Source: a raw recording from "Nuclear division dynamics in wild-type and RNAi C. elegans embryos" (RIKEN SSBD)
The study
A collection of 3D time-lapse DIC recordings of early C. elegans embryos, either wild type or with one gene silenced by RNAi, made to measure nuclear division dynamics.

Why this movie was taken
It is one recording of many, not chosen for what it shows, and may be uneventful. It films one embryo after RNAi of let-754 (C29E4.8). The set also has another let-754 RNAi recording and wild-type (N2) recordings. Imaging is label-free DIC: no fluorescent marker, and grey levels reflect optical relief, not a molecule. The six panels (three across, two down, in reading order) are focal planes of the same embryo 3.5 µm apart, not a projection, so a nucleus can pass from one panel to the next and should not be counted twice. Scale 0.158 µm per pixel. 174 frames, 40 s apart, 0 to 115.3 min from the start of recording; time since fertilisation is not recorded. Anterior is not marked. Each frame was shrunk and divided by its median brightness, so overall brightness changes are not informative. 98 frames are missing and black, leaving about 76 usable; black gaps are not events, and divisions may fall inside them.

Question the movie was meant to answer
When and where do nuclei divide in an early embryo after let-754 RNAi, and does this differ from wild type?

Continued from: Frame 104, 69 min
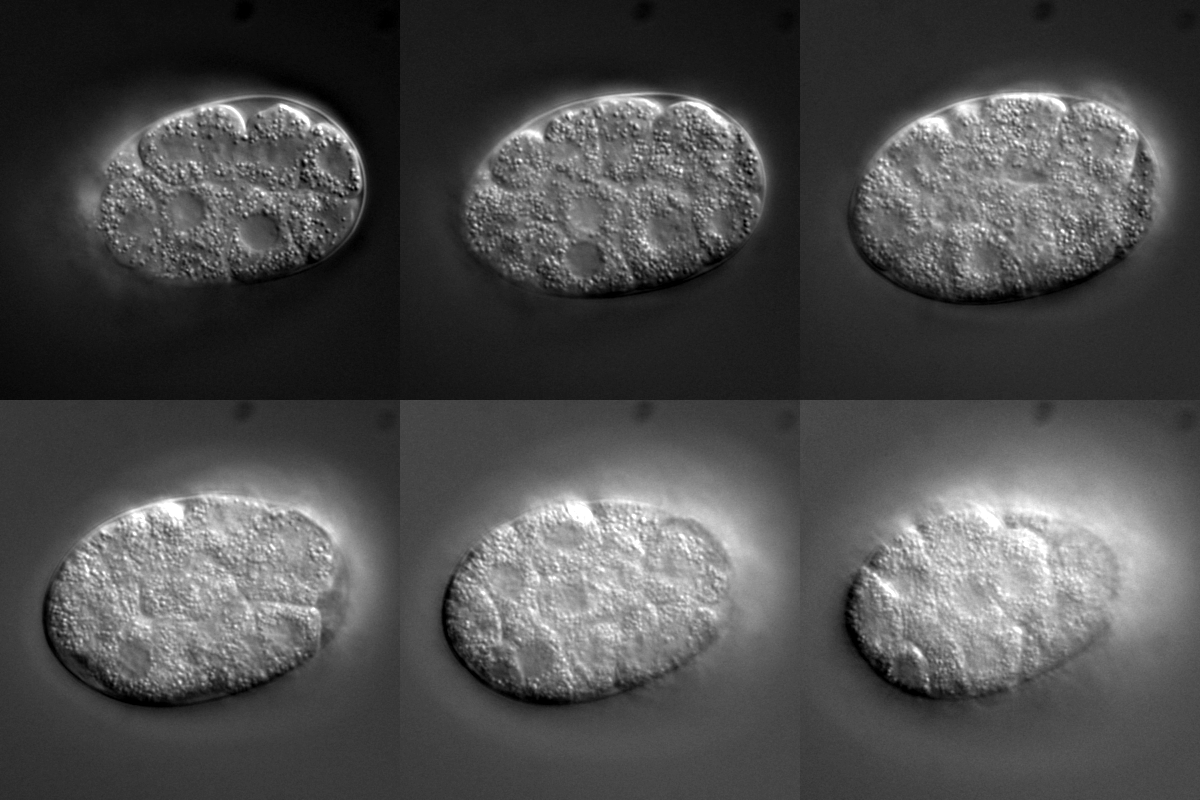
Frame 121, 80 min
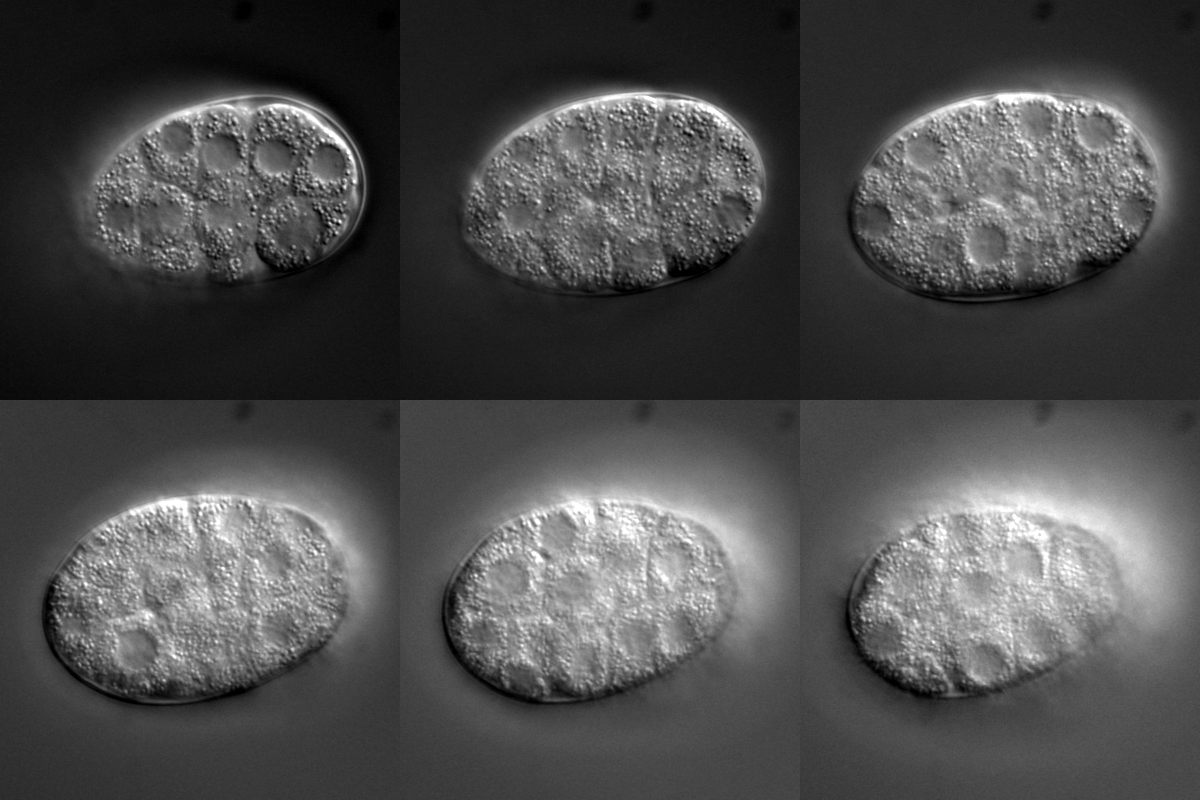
The AB lineage has finished its fifth round and its descendants are back in interphase, while the two MS daughters have now entered mitosis. By 71 min the stretched dorsal AB cell is cut through at its notch, confirming cytokinesis. Small smooth nuclei reappear on both sides and are sharp by 73 min. Sixteen AB cells are expected, though not every sister pair can be traced through the planes; with two cells each from MS, E and C, plus D and P4, that would make the 24-cell stage. The dorsal notch narrows by 80 min, probably as cortical tension falls and contacts spread.

D and P4, still domed against their neighbours at 71-73 min, each hold a nucleus and flatten by 80 min. P4 stays small and close to a presumed E daughter.

MSa and MSp nuclei swell until about 75 min, begin to blur at 76 min and are gone by 77 min, about 24 min after MS lost its own. By 80 min broad, vague clear areas and new ventral clefts replace them, suggesting spindles or early cytokinesis.

The two presumed E daughters keep large, sharp nuclei, so they lag MS. In wild type Ea and Ep take 40-42 min per cycle against 22-24 min for MSa and MSp (PMC4152275), and they ingress around this stage, but ingression is not evident. The C daughters also remain in interphase. Lineage order resembles wild type, with no let-754 RNAi arrest.

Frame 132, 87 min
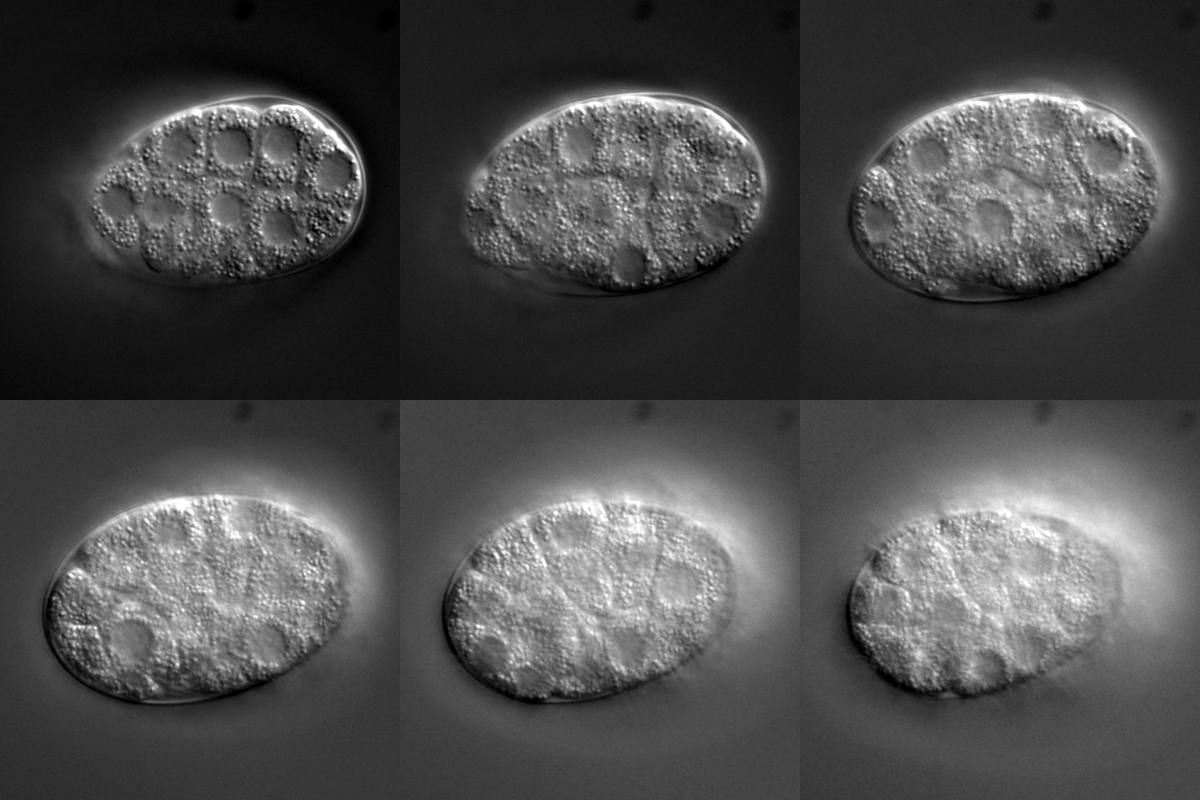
The MS lineage has finished this division and returned to interphase, while the C daughters are dividing. At 85 min the vague zones seen at 80 min have become small nuclei. By 87 min three sharp ones lie below the AB row in the shallowest plane and a fourth lies more ventrally, one plane deeper; these are plausibly the four MS granddaughters, though sister pairs are not all traceable. A further nucleus at the posterior end of the shallow row stayed sharp while MS divided, so it probably belongs to an AB cell. The ventral clefts have closed as the cells spread together.

In a deeper posterior plane, the two neighbouring nuclei of the C daughters, clear at 80 min, are lost by 85 min, and fresh boundaries appear by 87 min. C dividing after MS fits wild type.

The presumed E daughters remain in interphase. One nucleus lies farther from the ventral surface, by roughly 3 µm since 80 min, while the central gap widens and a ventral space opens beneath the eggshell. This could be early ingression, which in wild type begins near the 26-cell stage by apical actomyosin constriction (PMC10081768), or displacement by dividing neighbours. D and P4 keep their nuclei, and AB nuclei are large and intact. let-754 RNAi still shows no arrest.

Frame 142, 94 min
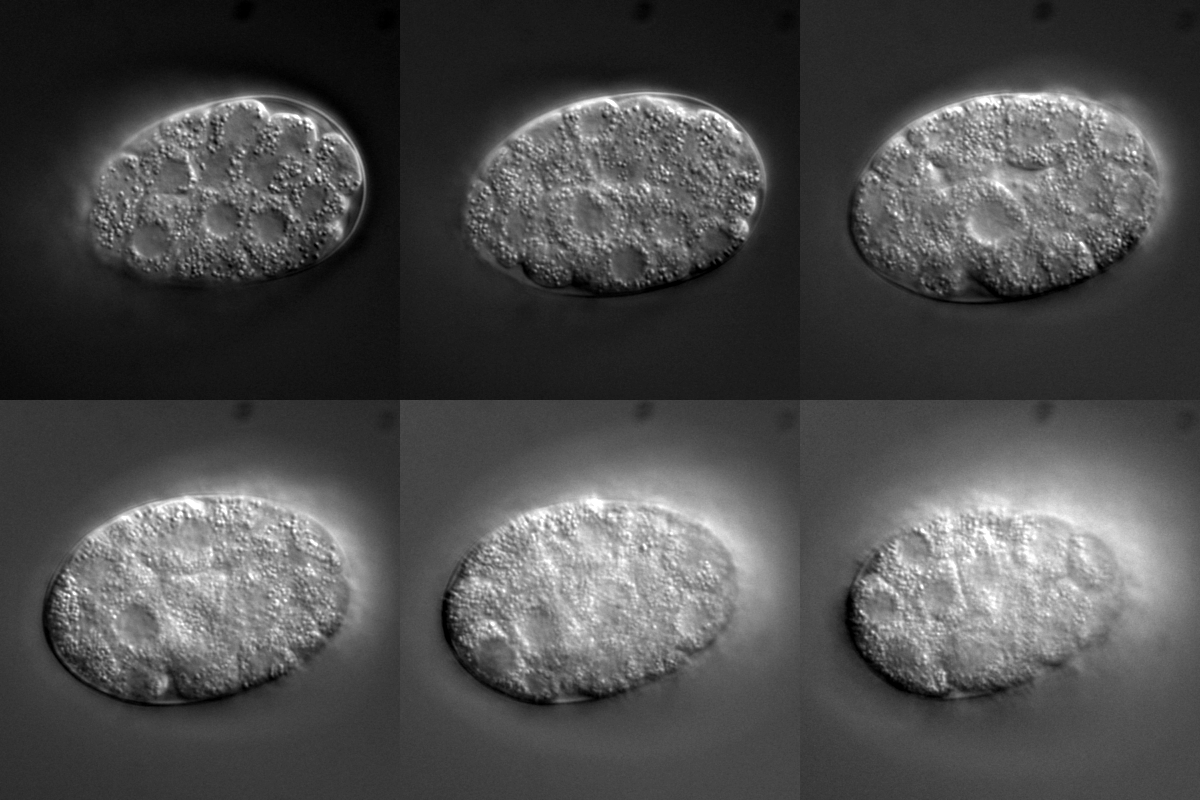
The AB lineage has entered its sixth round of mitosis, while the presumed E daughters remain in prolonged interphase. At 91 min two dorsal AB nuclei are still sharp, though another beside them has blurred. By 93 min dorsal outlines are mostly lost, so envelope breakdown is spread over a few minutes. At 94 min rounded bulges separated by clefts line the dorsal surface and the posterior end, where the AB cell beside the MS row blurs and rounds with the others. AB32 is not yet traceable.

This entry comes roughly 25 min after the last, against about 18 min before. Two wild-type recordings of this set lengthen by the same step, so this is not a let-754 effect. In other work AB cycles lengthen as cells get smaller (PMC4309120).

The MS granddaughters stay in interphase with sharp nuclei, as do the cells of the deeper posterior group.

Both presumed E nuclei stay sharp and large, one now farther inward, as the ventral cleft deepens between neighbouring cells. This strengthens the case for ingression, but apical constriction itself is not visible.

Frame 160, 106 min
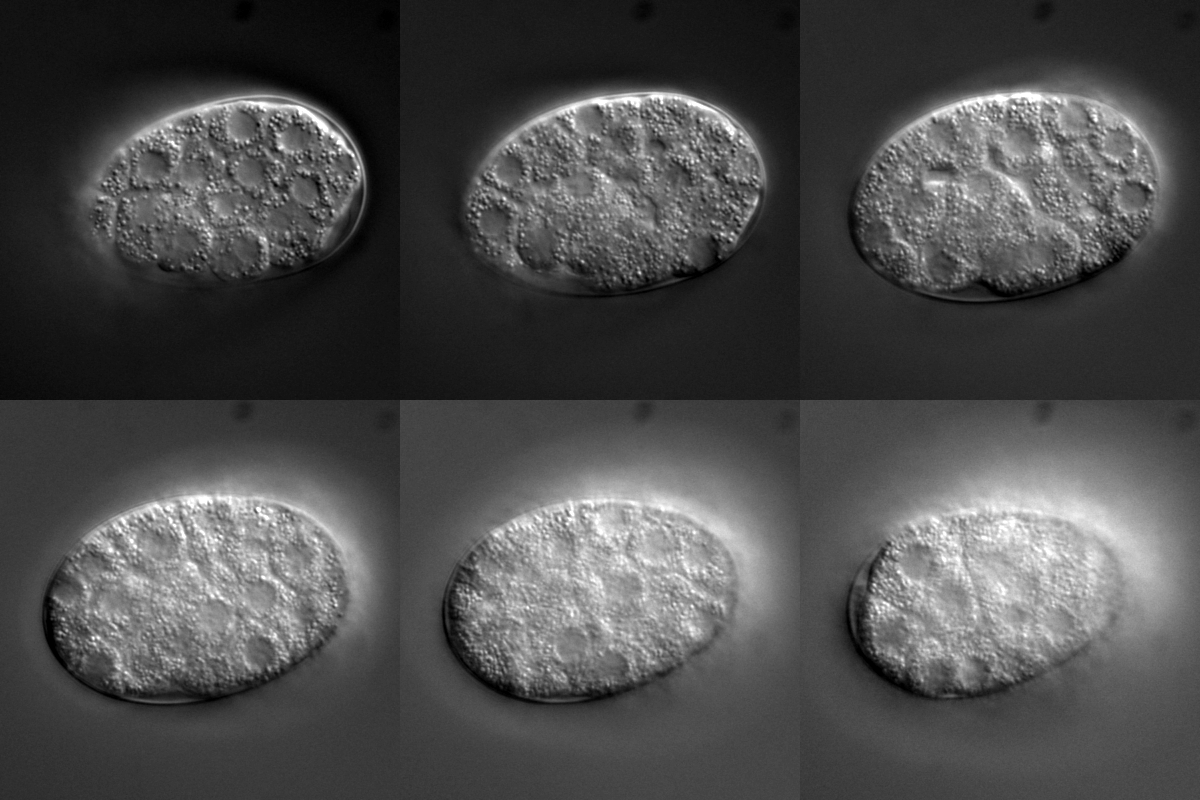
The AB lineage has completed most or all of its sixth round and returned to interphase, while the MS granddaughters and the presumed E daughters enter mitosis. By 102 min the dorsal clefts seen at 94 min have largely smoothed and many small nuclei line the dorsal side and ends. By 106 min they are sharp in several planes. About 32 AB cells are expected, but I cannot count them all.

Two of the shallow ventral nuclei, probably of MS granddaughters, are blurring at 102 min, and by 106 min broad vague zones lie in rounded cells. This suggests envelope breakdown, with cortical tension rounding the cells, about 25 min after the MS daughters did the same.

Both large presumed E nuclei, still sharp at 95 min, are already gone by 102 min. At 106 min a big granular cell with a domed inner boundary occupies their place, so E is probably dividing too. E's own nucleus was lost near 56-57 min, so this cycle took roughly 39-46 min, in line with 40-42 min in wild type (PMC4152275). The domed cell appears to extend toward the ventral surface, so complete ingression before division is not established; its identity is inferred from position. let-754 RNAi still shows no general arrest.

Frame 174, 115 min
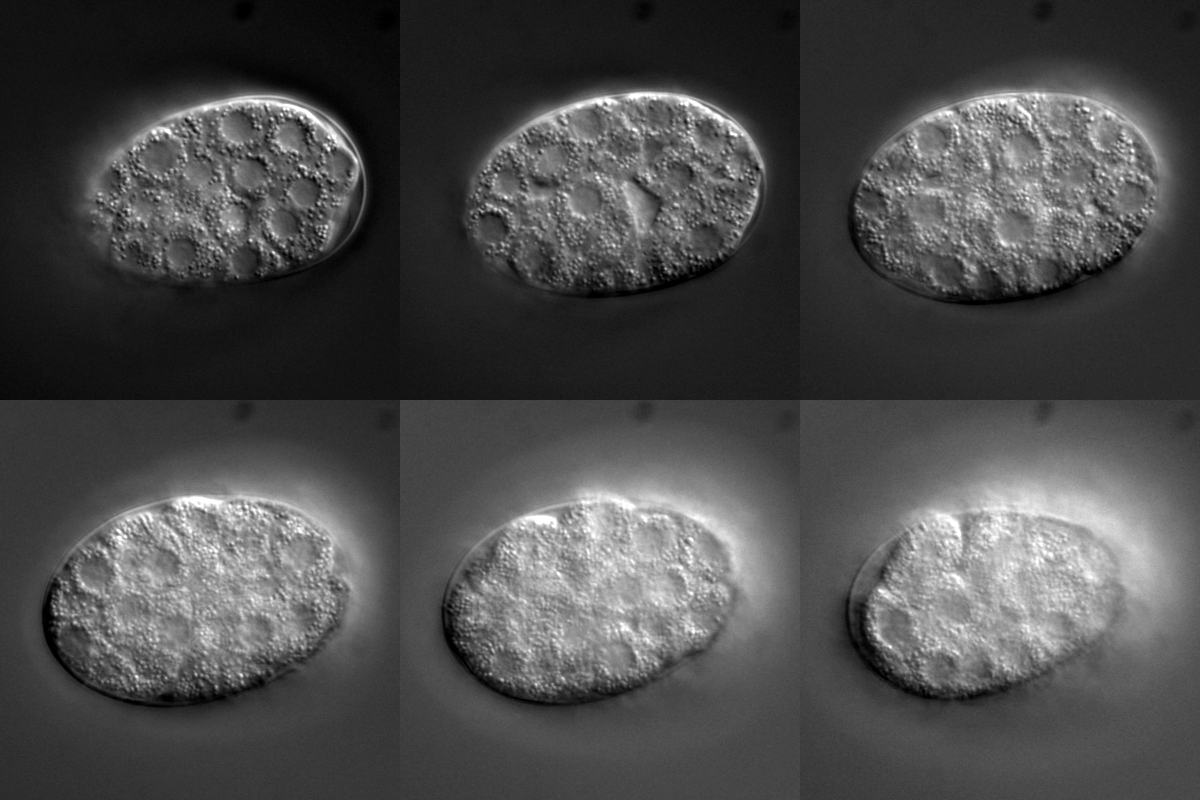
The ventral cells have finished dividing and returned to interphase. From 109 min nuclei reappear in the shallow ventral cells, and they are sharp by 115 min. The ventral clefts have closed as daughters spread, probably as cortical tension falls.

The large domed cell, possibly E, is no longer traceable as one. From 109-110 min smooth nuclei lie in its place at neighbouring depths beside a wedge-shaped central gap, so it has probably divided. Their inner position fits wild-type gut precursors, but identity and complete ingression remain unproven; the gap may be remodelled blastocoel.

AB nuclei are mostly large and sharp. In the deepest plane, however, a posterior-dorsal cell rounds from 112 min, its nucleus swells, then blurs by 115 min as clefts deepen beside it. It is probably entering mitosis, but could be AB or C.

The recording ends with division continuing. let-754 RNAi caused no general arrest or clear order defect here, and the AB rounds kept the pace of two wild-type recordings of this set. Gaps still hide changes of a minute or so, and later lineages cannot all be timed.

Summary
Maternal polarity and an AB-led lineage clock cut this embryo into unequal cells that divide in sequence. At 0 min the zygote had a pseudocleavage furrow and separate pronuclei. By 1 min the furrow had relaxed and the pronuclei had met. The zygote furrowed at 8 min and by 12 min had given AB and a smaller P1, probably through posterior pulling on the spindle. AB divided at 21-23 min and P1 about two minutes later, giving four cells at 25 min. AB's daughters neared envelope breakdown at 33 min; they and then EMS divided in the gap between 33 and 39 min, and P2 by 43 min. AB cells re-entered mitosis as groups near 49, 67 and 91-93 min. MS followed the AB group from 54 min, then E by 60 min, C by 65 min and P3 by 69 min, giving probable D and P4. MS and then C daughters divided again at 77-87 min, and E daughters only after 95 min. Between mitoses, nuclei re-formed and swelled while cells spread against their neighbours. Cell rounding and clefts, probably from cortical actomyosin tension, accompanied division. By 115 min many small cells surrounded a central gap, and division was continuing.

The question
This movie largely answers the question for this one embryo: order, spindle axes, unequal divisions and AB timing look wild type. The four-cell layout is complete at 25 min, eight cells are in interphase at 47 min, and AB cells are in mitosis at 69 min while MSa and MSp keep sharp nuclei. In two N2 recordings of the set the last two intervals between AB rounds were about 18 and 25 min; here they were also about 18 and 25 min. The effect of let-754 RNAi remains open, because the second RNAi embryo of the set ran slower: about 23 min between the corresponding AB rounds, and no next round seen at least 28 min later. Its recording also has many gaps. Two embryos that differ cannot separate variable knockdown from temperature or handling. Knockdown was not verified, so a normal course here could mean weak RNAi, stored maternal protein or ATP, or redundancy.

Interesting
1. AB cells rounded and clefts opened minutes before their envelopes visibly broke down (31, 47, 65 min). Cortical tension may rise before mitosis; in other work cortical myosin already rises in AB late in the two-cell stage (PMC3254656). The timing is fairly secure, the cause is not. Imaging myosin and a nuclear marker together, with laser cuts of the cortex, would test it.

2. AB mitotic entries were about 15-16, then 18, then 25 min apart. N2 embryos lengthened alike, so this is normal slowing, perhaps tied to smaller cell size (PMC4309120), not an energy shortage. The slower second RNAi embryo is the better place to look for one. Tracking histone-labelled AB nuclei in N2 and verified let-754 RNAi embryos at one temperature, with an ATP sensor, would test it.

3. Two presumed E nuclei stayed in interphase until at least 95 min and were gone by 102 min, a cycle of roughly 39-46 min against about 24 min for the MS daughters; wild type takes 40-42 and 22-24 min (PMC4152275). One moved inward as a ventral cleft deepened. This could be gut-precursor ingression, with moderate confidence: timing and position fit E, but identity was inferred. An END-1 or END-3 reporter with membrane and myosin markers would test it.

